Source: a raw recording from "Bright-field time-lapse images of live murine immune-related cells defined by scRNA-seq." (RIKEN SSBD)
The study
The depositors filmed single live mouse cells, then isolated each with an automated cell picker and assigned its type by single-cell RNA sequencing. One set covers three cell lines (T cell, leukemia, hematopoietic progenitor); the other covers primary blood CD4+ T, CD8+ T and B cells.

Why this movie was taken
It is one of many recordings pairing a cell's appearance over time with its sequenced type. It was not chosen for an event and may be uneventful. This cell was typed as the leukemia line; the three lines were apparently imaged as a mixture (inferred from the file name). No treatment, stimulus or control is recorded; medium, temperature and substrate are unknown. Greyscale bright field, 20x objective, one focal plane, no fluorescent marker: brightness is optical contrast and depends on focus. One panel, 30 frames, 1 min apart, 0 to 29 min. The field is 32 x 32 µm, enlarged 4x from 100 x 100 px (0.08 µm per pixel as shown; true sampling 0.32 µm), with fixed contrast and no frames dropped or averaged. The crop appears re-centred on the cell in each frame (inferred), so travel across the dish cannot be read. No structure is labelled.

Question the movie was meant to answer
What do the outline, shape and internal texture of a live cell of this type look like over about half an hour, and do they change?

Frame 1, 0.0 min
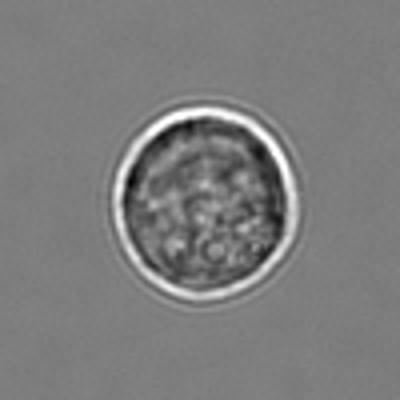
This is a single mouse leukemia cell, a blood-lineage cell that grows in suspension without needing to spread on a surface. Its plasma membrane rests on a thin contractile actomyosin cortex, and cortical tension, balanced by internal pressure, normally rounds such a cell. Inside, leukemic blasts typically carry a large nucleus in a narrow cytoplasm packed with mitochondria, vesicles and ribosomes, which motors and thermally or metabolically driven jostling keep moving. The recording asks how stable the outline and interior of such an unstimulated cell are over half an hour; the type itself comes from sequencing, not from its appearance.

At the start the cell is rounded and apparently intact, about 13–14 µm across, with an unbroken smooth margin and no blebs, pseudopod or cleavage furrow. The slight flattening and blunt corner on one lower flank suggest mildly uneven cortical tension or a local contact. The interior is coarsely granular, as expected of a cytoplasm full of organelles, and a ring-shaped body about 1.5 µm wide near the lower margin is probably a vacuole or lipid droplet. No nuclear border can be traced with confidence, so a cell in interphase is likely, but early mitosis, which also rounds cells, cannot be excluded.

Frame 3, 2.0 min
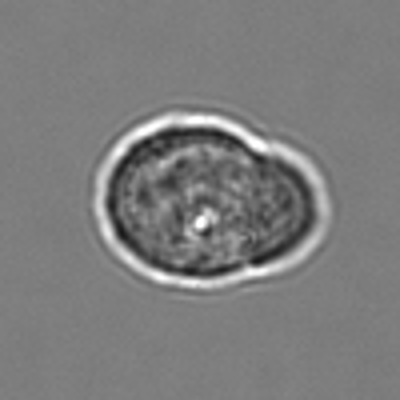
The cell has left its rounded resting state and is actively reshaping its cortex, probably by local actin assembly and pressure-driven outflow where the cortex weakens. At 1 min it has put out a thin, faint protrusion from its upper margin and tapered on the right flank, where the rim is interrupted and faint material lies beyond it. By 2 min the thin protrusion has gone and the right flank has become a broad lobe about 5 µm long, set off by shallow notches, making the cell roughly 18 by 13 µm.

Granular texture fills the lobe, so cytoplasm has probably flowed in, favouring a broad pseudopod or mature bleb over a fresh, clear bleb. The notches could be a contractile neck, but the lopsided shape and speed argue against cytokinesis. This pliable cortex also makes the early mitosis left open before less likely, since mitotic cells usually stay stiffly round. The refractile body now bright near the centre may be the earlier vacuole or droplet at a different focus.

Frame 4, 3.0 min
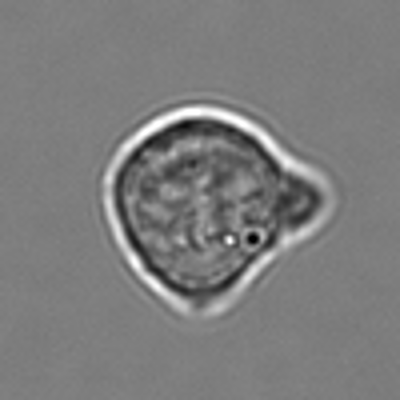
The cell is probably drawing its side lobe back while its cortex gives way at a second site, so contraction and outflow seem to be running at once in different places. In one minute the broad, granule-filled lobe has shrunk to a blunt cone about 4 µm long and 6 µm across its base, while the main body has rounded up. Myosin pulling on actin newly rebuilt beneath the lobe's membrane would return its contents this way. A fresh protrusion replacing the old lobe, or the cell rolling, cannot be excluded at this interval.

The lower margin now comes to a point with a fainter rim, perhaps a new outward push. A lobe that narrows without dividing the cell further weakens cytokinesis.

Two compact bodies, about 1 µm across and opposite in contrast, now lie near the lobe's base. They are probably droplets or vesicles at different depths, so the earlier single-body identification is uncertain.

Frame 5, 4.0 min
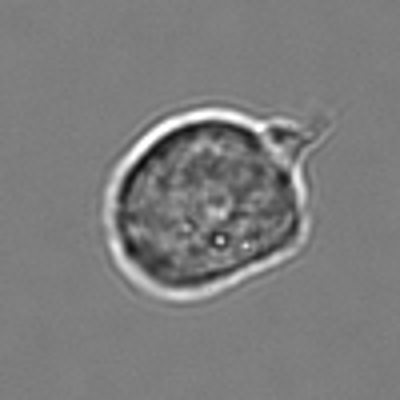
The cell has largely withdrawn its broad lobe within a minute and now carries a thinner, tapered protrusion at its upper right shoulder, so cortical remodelling is continuing but changing in form. The new protrusion is about 4 µm wide at its base and narrows to a faint strand. That looks less like a pressure-filled bleb and more like an actin-supported sheet with a filopodium, or a tail left by retracting membrane that still sticks to the dish; a single focal plane cannot separate these. A pale oblique band at its base could be the body's edge seen through a thin overlapping fold.

The pointed lower margin has rounded off, so any push there was brief, while the adjoining flank has flattened into a blunt lower right corner.

Two compact bodies remain in the lower cytoplasm, both now bright, which supports a focus effect behind their earlier opposite contrast. Their similar position argues against simple in-plane rotation carrying the lobe upward, though tilting remains possible.

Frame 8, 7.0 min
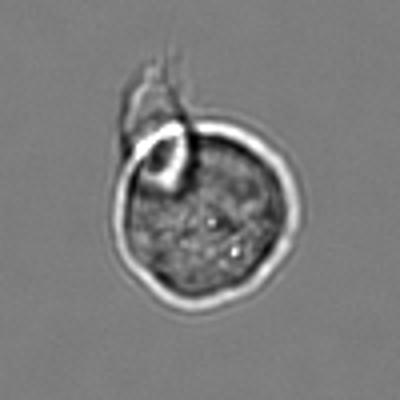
The cell has taken back its shoulder protrusion and is pushing out membrane about a quarter turn away, at its upper left, so its protrusive activity probably keeps restarting at new sites. The old protrusion was a stub by 5 min, when faint membrane already fringed the left and lower left margins. By 6 min the body was nearly round, with a beaded upper left rim and short ridges running inward, suggesting thin folds there. Within the next minute that region built a tapered sheet about 5–6 µm long, tipped with fine strands. This speed and thinness suggest branched-actin ruffling, perhaps with filopodia, rather than a bleb.

A sharply rimmed loop, about 4 by 5 µm, joins the sheet's base. It is probably a fold or cup overlying the body; a macropinocytic cup or a vacuole is possible, but fluid uptake is not shown. Three compact bodies were visible at 5 min, none at 6 min, and two are visible now, consistent with rolling or refocusing. Rolling could reposition protrusions, although the overlap at 5 min favours separate sites.

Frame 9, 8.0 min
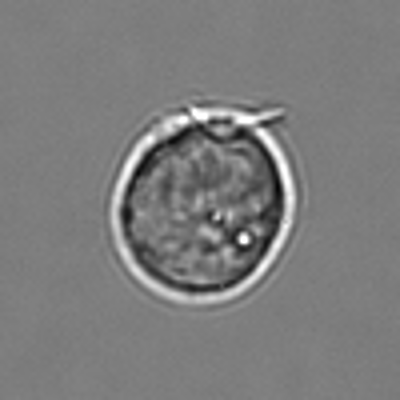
The cell has collapsed or folded its tapered sheet within a minute and rounded up beneath what remains, so the protrusion was probably a short-lived ruffle. Thin membrane now lies along the top of the cell, with a straight free tip about 3 µm long pointing toward the right shoulder. Beneath it, the body's edge dips to leave a shallow pocket about 3 µm wide. The old sheet may have swept across and been caught edge-on, or it may have withdrawn as a new fold rose beside it; one-minute sampling cannot separate these.

The sharply rimmed loop has gone and no comparable vacuole remains inside, favouring a surface fold over a stable vacuole, though fluid uptake is not excluded. Both compact bodies keep nearly the same positions, arguing against a large roll. The undulating lower flank has smoothed, suggesting that cortical tension is restoring roundness there while protrusive activity stays confined to the top.

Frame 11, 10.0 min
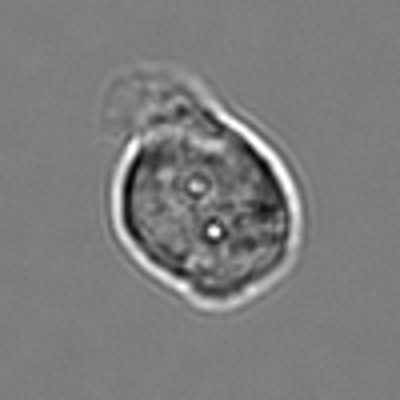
The cell has finished one protrusive cycle and started another: it resorbed its thin fold, rounded into an oval by 9 min, then pushed out a broad, rounded protrusion from its upper left shoulder by 10 min. The oval was smooth except for a short beaded break low on its left flank, backed by a dark patch, probably a small crease that closed within the minute. The new front is about 8–9 µm wide and reaches at least 5 µm beyond the body. Granules fill its base but leave a faint, clear outer margin, suggesting a flat, actin-driven pseudopod into which cytoplasm is starting to flow. A fresh bleb could also look clear and rounded, and one minute is too coarse to rule it out.

The opposite margin now bears a small bulge, about 5 µm wide, beside a shallow notch. This could be contraction at a transient rear, but sustained polarity is not yet shown. Activity is therefore no longer confined to the top, as at 8 min.

One compact body faded at 9 min, and the two visible now lie farther apart and nearly in line with the long axis. Internal flow or tilting probably shifted them, though the fainter one's identity is uncertain.

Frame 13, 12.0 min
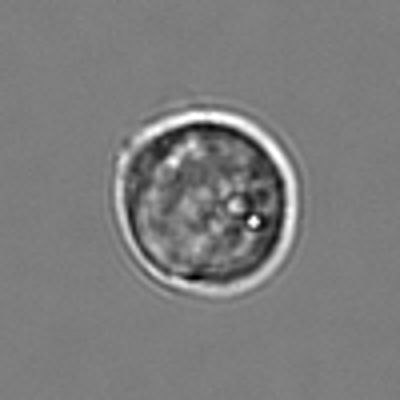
The cell has withdrawn its broad front and returned to a round shape about 14 µm across, so contraction probably outpaced protrusion and cortical tension evened out. Most of the withdrawal took under a minute: by 11 min only a faint membrane fringe on the left flank and a fine spike near the upper right shoulder remained, probably thin folds or retraction fibres. The right flank was then blunt and angular; by 12 min it had rounded too. The rear bulge seen at 10 min has also gone, so that front–rear arrangement did not become stable polarity.

The two compact bodies shifted toward the right flank, and their separation fell from about 4 to 2 µm. Their joining line turned mainly before 11 min, then shortened, which suggests tilting or rolling of the cell, although cytoplasmic flow could also bring them together. A short refractile ridge beneath the slightly uneven upper left margin may be a residual membrane fold or organelles gathered there.

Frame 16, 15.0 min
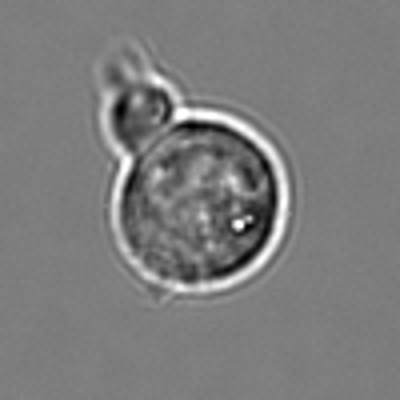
The cell has switched from thin, fine protrusions to one large, constricted outgrowth, probably a bleb driven by internal pressure where its cortex weakened or came off the membrane. At 13 min it stretched to about 17 µm, with a blunt upper left lobe, a concave left flank and a fine fringe. By 14 min it had drawn that lobe in and put out a straight spike about 4 µm long from its lower left margin, either a filopodium or a retraction fibre; only a faint stub remains.

Within the last minute it produced a rounded lobe about 5 µm wide in the same upper left region, capped by faint, thin membrane that may be a ruffle or a second outflow. Granules and a small ring-shaped vesicle inside suggest cytoplasm has entered. The main body is round but slightly smaller, its projected area down by roughly 8%, as expected if its contents fed the lobe. The body's contour still crosses the base, possibly as residual cortex, although overlap or a small neighbour in contact could look the same. The uncleaved round body and single lobe argue against cytokinesis and widespread apoptotic blebbing.

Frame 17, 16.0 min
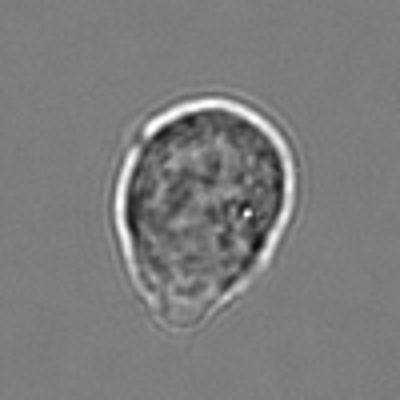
The cell has probably drawn its constricted lobe back in and opened an outflow on the far side, about 140° away round the cell, which fits a pressurised cytoplasm moving toward whichever cortical site yields. In neutrophil-like HL-60 cells, switching on contraction locally does raise blebs at the opposite end [PMC13279283], but contraction at the old lobe site is a guess here. The lobe and its thin cap vanished within a minute, leaving a short break in the rim where its base had been, perhaps a residual fold or cortical scar. The body's projected area grew to roughly that of the earlier body and lobe combined, favouring resorption over departure of a small neighbour, although flattening could also enlarge it.

The cell is now a teardrop, about 18–19 by 14 µm. Its tapered end emerges near the earlier spike stub and is filled with granules almost to a blunt, thin-rimmed tip about 4 µm wide. This suggests a broad pseudopod or cytoplasm-filled bleb. The remaining bright compact body has barely moved, arguing against in-plane rolling; its partner has faded, probably by leaving focus.

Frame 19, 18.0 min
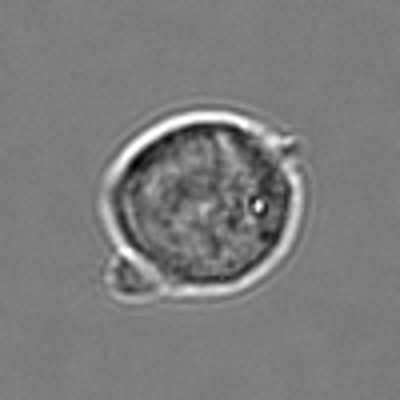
The cell pulled in its broad tapered end and restarted protrusion on the lower left flank within two minutes, so its cortex probably still cycles between contraction and local release without lasting polarity. By 17 min the blunt tip had gone, leaving an oval body and two straight spikes about 3 µm long, roughly 4 µm apart. By 18 min the spikes were gone and a lobe about 4–5 µm wide stood in much the same region. The spikes may have been filopodia or the edges of thin folds; a membrane sheet spreading between them could have made the lobe, but a bleb inflating there is also possible.

The body's contour again crosses the lobe's base. Its recurrence at a new site makes the contacting neighbour considered at 15 min less likely. A short forked tuft, probably a small ruffle, now interrupts the rim at the upper right shoulder. The earlier upper left break had closed by 17 min, favouring a transient fold or quickly repaired cortex. The bright compact body moved only slightly overall, arguing against a large roll.

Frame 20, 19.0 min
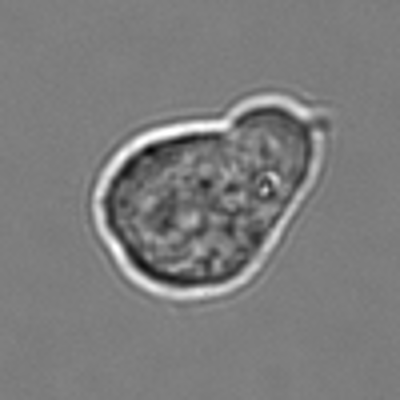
The cell has resorbed its lower left lobe and opened a larger outflow at nearly the opposite pole, repeating the switch seen between 15 and 16 min. The new lobe, about 8 µm wide, rises at the upper right shoulder where the forked tuft interrupted the rim, and a short tuft still breaks the rim at its tip. That site may have been a weak or actively remodelled patch of cortex that yielded as contraction elsewhere raised internal pressure.

Granules fill the lobe's base and thin toward its clearer outer edge, and no body contour crosses its wide neck, suggesting open continuity with the cytoplasm. A large bleb or a blunt pseudopod fits. The notch indents one flank while the other runs straight, which does not suggest a cleavage furrow.

The bright compact body now lies about 1–2 µm nearer the lobe, perhaps carried by inflow, although re-centring of the crop makes this uncertain. A crescent beside it may be its partner or a vesicle coming into focus.

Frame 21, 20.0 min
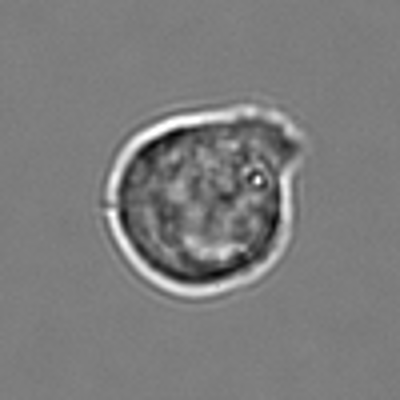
The cell has drawn most of its large lobe back into the body, probably by actomyosin contraction beneath the lobe's membrane, and is about 14 µm across and nearly round again. The upper right shoulder keeps only a short, hooked point about 2 µm long above a shallow notch. The rim there is uneven and beaded, as expected if membrane crumples into folds when a bleb retracts, although a small actin-driven ruffle could look the same. Rounding without a furrow or separated daughter again argues against division.

At the opposite flank, a narrow break with a faint line outside the rim may be a fine filopodium or retraction fibre; no lobe has opened there yet.

The bright compact body has shifted by only about 1 µm and now sits within partial rings, with a fainter spot about 1 µm to one side. The crescent noted at 19 min may therefore be its optical halo, an enclosing vesicle or its out-of-focus partner, which lay about as close at 15 min. A bright arc about 5 µm long in the lower cytoplasm may be gathered organelles or a nuclear edge entering focus.

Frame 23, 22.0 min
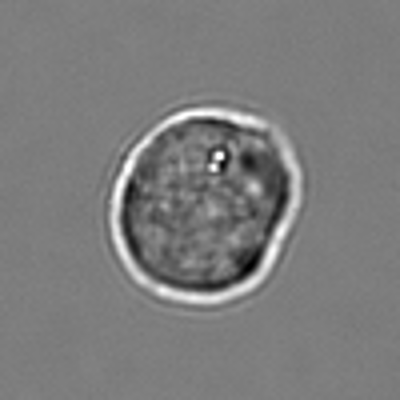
The cell has finished resorbing its upper right lobe and kept redistributing tension: it stretched for about a minute, then rounded up around a low new bulge. At 21 min it is egg-shaped, about 17 by 14 µm, with a broad end toward the old lobe and a granule-filled taper at the lower pole. The hooked point has become a gap in the rim with a fine beaded line running inward. Its outer part is probably a membrane crease left by retraction; the two innermost beads, about 1 µm apart, are probably the compact bodies. The fine break on the left flank has closed without producing a lobe.

By 22 min the taper is gone, and the same shoulder bears a shallow bulge with a fainter rim beginning at a small step. This cortex may have yielded again, or be a flattened ruffle; the straightened lower right flank could reflect contraction nearby.

Two bright bodies now touch or nearly touch, about 3–4 µm from the single body's position at 20 min and roughly 50° farther round the cell's centre. They are probably the old pair back in focus. Their shift and the finer internal texture suggest flow, turning or tilting of the cell, or a new focal depth; fusion is not shown.

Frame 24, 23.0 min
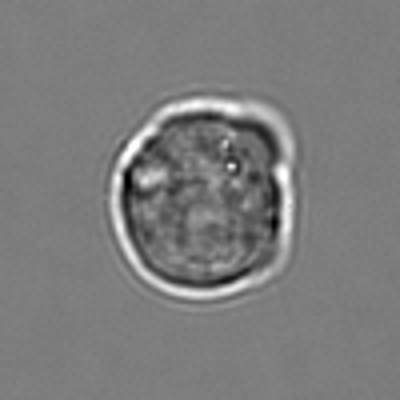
The cell is letting its cortex yield at two places along the right flank at once, with pressure probably escaping as shallow blebs. At the upper right shoulder, the low bulge has become a rounder dome about 6 µm wide and 1–2 µm high. Its smooth, nearly granule-free interior suggests fluid has entered ahead of organelles, favouring a young bleb over the flattened ruffle considered at 22 min, although a blunt actin-filled pseudopod could also exclude granules. The lower part of that bulge has drawn in to a sharp, bright notch, perhaps where cortex remains attached or is contracting.

The lower right flank, straight a minute ago, now swells slightly behind a faint rim. A fine arc continues the body's curve inside it, possibly residual cortex or a nuclear edge.

The two bright bodies have separated from about 1 to 2 µm, so they had not fused; one has dimmed, suggesting a depth difference. A bright patch beneath the indented upper left margin is probably a membrane fold or gathered organelles.

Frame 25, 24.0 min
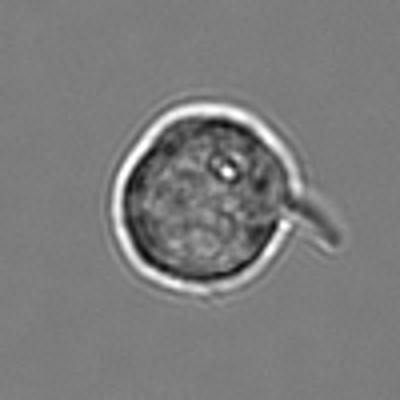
The cell has taken back both shallow bulges on its right flank and gathered its protrusive activity into one narrow projection, while tension restored a nearly round body about 14 µm across. The projection, about 5 µm long, leaves the flank just below the notch seen at 23 min, through a gap in the rim about 3 µm wide. It is blunt, slightly curved and free of visible granules. Its width, roughly 1–2 µm, seems too great for a single filopodium, so it is more likely an actin-supported ruffle seen edge-on or a slender pseudopod. Membrane left over from the bulges may have folded into it, though one-minute sampling cannot show this. A pale line running inward from its base may be a crease.

The upper left bright patch has vanished as that margin smoothed, favouring a transient fold over gathered organelles. The brighter compact body has barely moved, arguing against a large roll; its partner cannot be identified confidently among the faint spots beside it.

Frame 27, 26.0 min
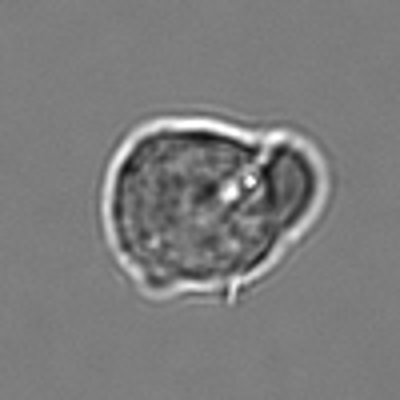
The cell has kept its right flank as the main outflow site for another two minutes, probably by turning the slender projection's base into a pressure-driven lobe and then rebuilding it. By 25 min the projection had given way to a blunt lobe about 5 µm long, with a sharp notch below, granules in its base and a ragged tip, suggesting cytoplasm flowing in behind a ruffling edge.

By 26 min the lobe is a smooth, largely granule-free dome about 8 µm wide. The body's contour crosses its base like residual cortex, favouring a bleb. The sharp notch is now on its upper side, so a second bleb may have replaced the first, or the outflow swept along the flank.

A shallow swelling at the lower pole at 25 min has gone; a small bulge and a spike about 2 µm long now mark the lower margin. A bright crease runs inward from the upper notch toward the two compact bodies. These were dim and close together at 25 min but are now bright and about 2 µm apart, probably shifted by flow or tilting.

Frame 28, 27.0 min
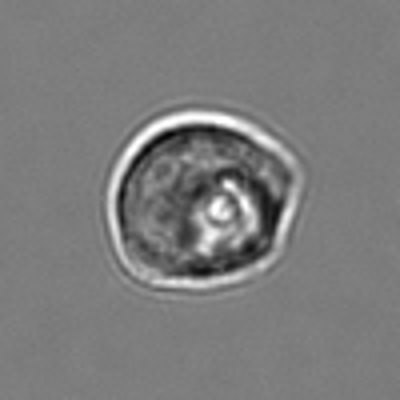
The cell has taken its large right-flank dome back within a minute and is again a compact body, about 15–16 by 14 µm, probably because contractile cortex re-formed beneath the dome's membrane. The flank is now nearly straight for about 6 µm below a blunt corner, as if tension there still exceeds that of the rounder opposite side. The lower spike and small bulge have gone too, so no protrusion remains visible at the margin.

The interior changed as much as the outline. A bright arc about 5 µm long now curves around an enlarged, ringed bright body, with a dark zone between the arc and the flattened flank. Retracting membrane may have crumpled into a fold over the body, or the dome may have tipped above or below it and be seen face-on; inflowing organelles or a large vesicle are also possible. The ringed body is probably one of the earlier pair at a different focus, but its partner cannot be told from the arc.

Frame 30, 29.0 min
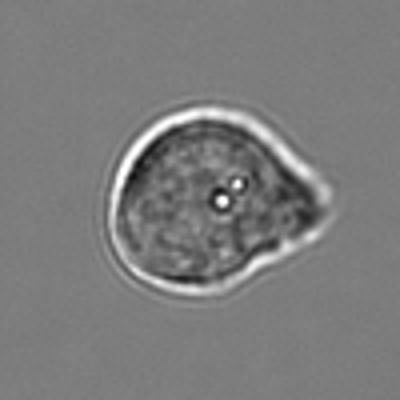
The cell has cleared the fold from its interior, rounded up, and then yielded once more on its right flank, so the cycle of contraction and local outflow continues to the last frame. By 28 min the bright arc and dark zone were gone and the body was about 15 µm across, with a slightly larger projected area. This favours a transient fold or out-of-plane dome flattening back over a lasting large vesicle. The flattened flank had rounded, and a blunt bulge marked the lower pole.

By 29 min that bulge had gone and the right flank had become a granule-containing cone, making the cell about 18 by 14 µm. It grew where the rim was already fainter above a dark patch, perhaps weakened or remodelling cortex. Its concave lower side and faint-rimmed tip suggest a pseudopod, though a cytoplasm-filled bleb is possible. Both compact bodies have been sharp again since 28 min, about 2 µm apart and now close to the cell's centre, so they survived the upheaval and probably had only been obscured.

Over half an hour, the outline proved highly changeable, with no division, lasting polarity or visible breakdown.

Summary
This leukemia cell behaves as a pressurised, soft body inside a contractile cortex: where the cortex weakens or assembles actin, membrane moves out, and contraction then probably pulls it back. It began smooth and round, about 13–14 µm across (0 min), and reached about 18 µm with a side lobe by 2 min. Until about 14 min it made mostly thin folds, sheets and spikes (4, 7, 8 and 14 min), with a broad front at 10 min and a return to roundness by 12 min. Larger, cytoplasm-filled outgrowths then became prominent. Twice, one retracted as another appeared on the far side, about 140° away (15–16 min) and nearly opposite (18–19 min). From 22 min most outflow recurred on the right flank, including a dome at 26 min and a cone at 29 min. Most protrusions lasted a minute or two, the time blebs elsewhere take to retract [PMC4632591]. The body returned to about 14 µm each time it rounded, so the cell reshaped without lasting swelling or shrinkage. The compact bodies drifted from the lower to the upper right interior by 22 min, then ended near the centre. No division or breakdown occurred.

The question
The movie answers the question clearly for this cell's outline and partly for its interior. The outline changes repeatedly: it is round at 0 min, carries a thin fold at 8 min, is a teardrop at 16 min, bulges at 23 min and is a cone at 29 min, with near-round intervals at 12, 20 and 24 min. Its projected area stays within about 12% of its median throughout. The interior stays granular, with one to three bright bodies visible in most frames after the first, but one focal plane cannot separate real movement from tilting or refocusing, and no nucleus can be traced. One-minute sampling misses how protrusions start. Three other leukemia cells from the same set also kept changing shape, two of them more strongly than this one. A T cell made only gentle bulges, but a progenitor cell also put out lobes and small knobs, so restless outline is shared among these leukemia cells without being specific to them.

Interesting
First, lobes retracted as others opened across the cell (15–16 and 18–19 min). In neutrophil-like HL-60 cells, local contraction raises blebs at the opposite end [PMC13279283], but here the pairing may be chance: of eleven steps between distinct outgrowths, only two exceeded 135°, against about three expected at random. My confidence is low; imaging labelled actin and myosin every second, with and without myosin inhibition, would test it.

Second, outgrowths tended to recur near the last one: six of those eleven steps were within 45°, against about three expected. The right flank yielded at 2–3, 19–20 and 22–29 min. A retracted site may stay weak, or polarity may be starting. The recurrence is fairly clear, the cause uncertain. The brighter compact body swung about 100° round the cell's centre between 15 and 22 min, so if the whole cell turned, the same flank need not be the same cortex. Mapping membrane–cortex linkers such as ezrin over longer three-dimensional recordings would help.

Third, two compact bodies often appeared together, about 1–4 µm apart, and were sharp at 28 and 29 min; a third showed at 5 min. They may be tethered lipid droplets or vesicles, or neighbours by chance. My confidence is moderate that a pair persists and low on identity. Neutral-lipid and lysosome dyes with fast z-stacks would distinguish these possibilities.

